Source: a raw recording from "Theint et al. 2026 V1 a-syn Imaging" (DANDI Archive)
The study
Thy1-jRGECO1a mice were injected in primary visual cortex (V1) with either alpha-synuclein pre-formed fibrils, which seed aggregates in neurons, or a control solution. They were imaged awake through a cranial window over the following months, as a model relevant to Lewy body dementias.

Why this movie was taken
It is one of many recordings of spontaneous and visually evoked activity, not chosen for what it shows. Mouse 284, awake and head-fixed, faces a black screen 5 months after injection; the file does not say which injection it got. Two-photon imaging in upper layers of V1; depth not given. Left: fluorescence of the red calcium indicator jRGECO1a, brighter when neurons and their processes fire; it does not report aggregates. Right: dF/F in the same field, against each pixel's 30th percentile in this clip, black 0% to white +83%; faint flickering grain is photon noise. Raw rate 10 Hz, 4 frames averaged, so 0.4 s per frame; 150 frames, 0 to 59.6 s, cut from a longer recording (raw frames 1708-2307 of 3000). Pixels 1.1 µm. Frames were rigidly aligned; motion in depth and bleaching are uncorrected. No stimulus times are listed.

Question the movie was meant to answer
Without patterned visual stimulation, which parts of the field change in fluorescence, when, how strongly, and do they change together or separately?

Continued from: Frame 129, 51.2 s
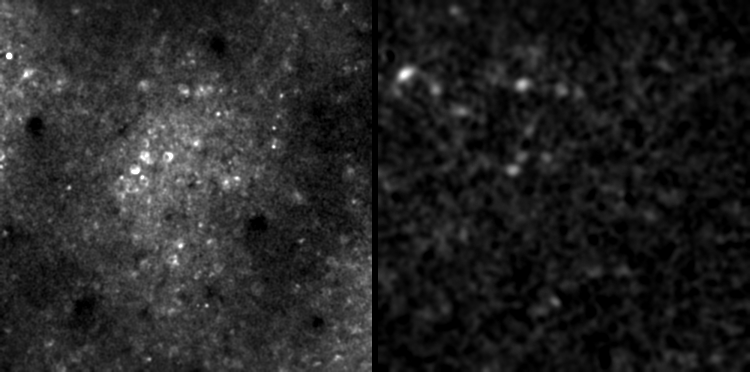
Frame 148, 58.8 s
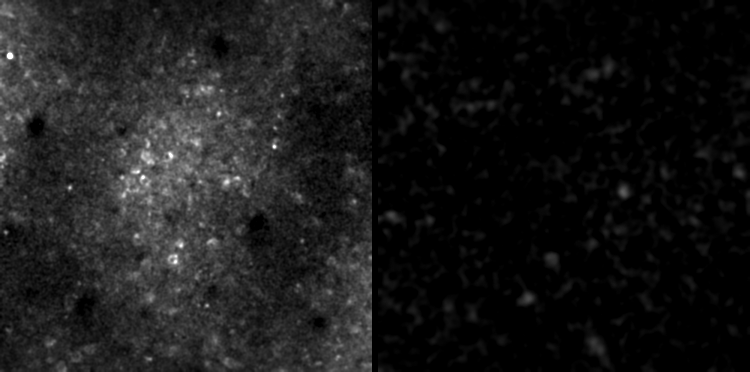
The network passes through several small swells separated by near silence and ends quiet again. By 52.4 s the upper-left cell and its companions are gone and the neuropil is below baseline; 1.2 s allows ample time for calcium to clear. A field-wide rise of about 6% at 53.2 s, with a dozen or so modest spots, is over by 53.6 s, when almost nothing is active.

At 54.4 s an upper-right cell reaches the top of the scale while the neuropil lifts mainly in the upper tissue, and upper-left cells join at 54.8 s. This regional rise is gone by 55.2 s. A weaker field-wide one follows at 56.4 s, when an upper-field source, a left-hand cell and the lower-edge soma brighten most. Successive swells with different territories and different leading cells fit fluctuating shared input that recruits a few neurons each time.

By 57.6 s the last swell has collapsed, yet a left-edge source, up since 56.0 s, holds in place, which suggests its own continued firing. At 58.8 s only faint spots remain. The central somata look much as they did at 51.6 to 52.0 s, so the quiet is probably a lull in firing rather than a loss of focus.

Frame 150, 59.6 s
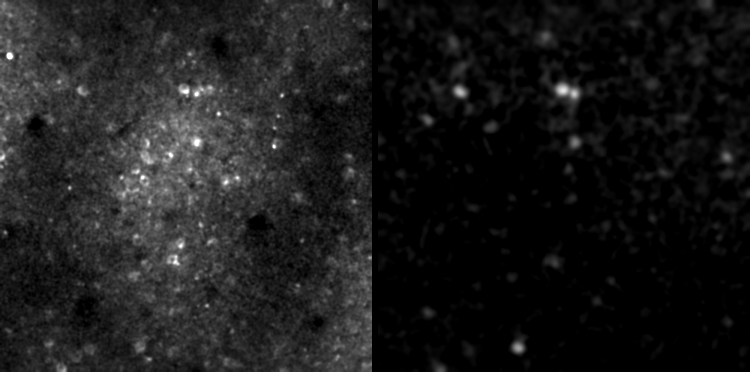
A few upper-field neurons emerge from near silence, building up over two steps while the neuropil stays at or just below baseline. A soma at the left end of the ringed row, the neuron that fired at 35.2 and 36.0 s, goes from baseline to a strong signal by 59.2 s and holds. Its immediate neighbour and an upper-left cell are modest at 59.2 s and strengthen in place by 59.6 s. Sustained firing would give this pattern. Shared local input could explain the adjacent pair, but the first cell has also fired without this neighbour. Only at 59.6 s do a soma below the pair and one near the lower border brighten, with a very faint neuropil signal in the upper tissue.

The central rings and the dark slit beside them are present before and during this build-up, and small steady specks change little, so firing is likelier than a drifting plane. The clip thus ends as it mostly ran, with strong signals in a few separate cells over weak neuropil, here without the broad rise that accompanied its busiest moments.

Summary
Pyramidal neurons in awake V1 receive recurrent, thalamic and arousal-related input. Spiking lets calcium into somata and neurites, and jRGECO1a reports it as a rapid rise and a fall that halves in about 0.11-0.18 s in V1 of these transgenic mice under anaesthesia (PMC6181368). For most of this minute the network fired sparsely: about five of 87 cell-sized sites were active in an average frame, and the active cells kept changing. The lower-edge soma was among the most recurrent, with sustained firing at 1.6-2.8 s and bursts to 24.4 and 35.6 s; the central soma held a plateau at 47.6-48.8 s. Brief neuropil swells appeared at 2.8, 4.0-4.4, 8.8, 10.0, 13.2-13.6, 23.6-24.4, 33.2, 34.4, 35.6 and 37.6 s, with weaker ones at 53.2 and 56.4 s. The largest reached 12-14% and most collapsed within about a second. Between them the network fell nearly silent, as at 34.0, 40.0 and 53.6 s. Many cells lost their signal in one 0.4 s frame, which clearance allows; small steady specks mostly kept their contrast, so movement in depth probably shaped only a minor part of the record.

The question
Mostly answered. Changes occur mainly in scattered cell-sized sites, many exceeding +60% and several saturating the +83% scale; the neuropil ranges only from about -6 to +14%. Sites change separately and together. Pairwise correlations are weak (mean about 0.03-0.07 beyond 25 µm), and strong cells can fire over neuropil at baseline, as at 47.6 and 59.2 s. Yet the number of active sites rises and falls with the neuropil (r about 0.76, and still 0.66 after overcorrecting for local neuropil), and its variance is about three times that of time-shuffled data. Up to 21 sites were active at 24.0 s, against about 15 expected at most by chance. The ringed central soma, with a burst at 26.8 s and another peaking at 28.4 s and silent by 29.2 s, gives the clearest single-cell transients. What drives the swells stays unresolved, since behaviour is not in the file. So does any effect of alpha-synuclein, because the injection is unknown; fibril-injected mice showed raised activity and synchrony in somatosensory cortex (PMC8643497), but one clip cannot test that.

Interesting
1. Steady specks right of centre stay bright while, for at least two of them, a cell body brightens and fades around the speck, as at 33.2 and 35.2 s. The central soma likewise has a fixed crescent that hardly responds while the rest fills to a disc. This favours unresponsive indicator in lysosomes over a varicose neurite, with moderate confidence. The disc may mean an optical section above or below the nucleus, or display saturation. Test: z-stacks, then lysosomal and phospho-synuclein staining of the same tissue.

2. From about 1.2 to 14.8 s activity was higher (about 8 active sites per frame, against 4-5 later), the neuropil was raised and fine structures were about 9% less crisp. The mouse may have been moving or aroused. Low confidence. Test: pupil and locomotion tracking aligned to the full recording.

3. Neighbouring sites sometimes rise together, most often the right-hand pair at 2.8, 4.0-4.4, 10.0 and 34.4 s. One can outlast the other, so they are probably two cells, perhaps sharing local input. Across the field, close pairs are hardly more correlated than distant ones. Test: motion-corrected pairwise correlations against distance over the full recording.

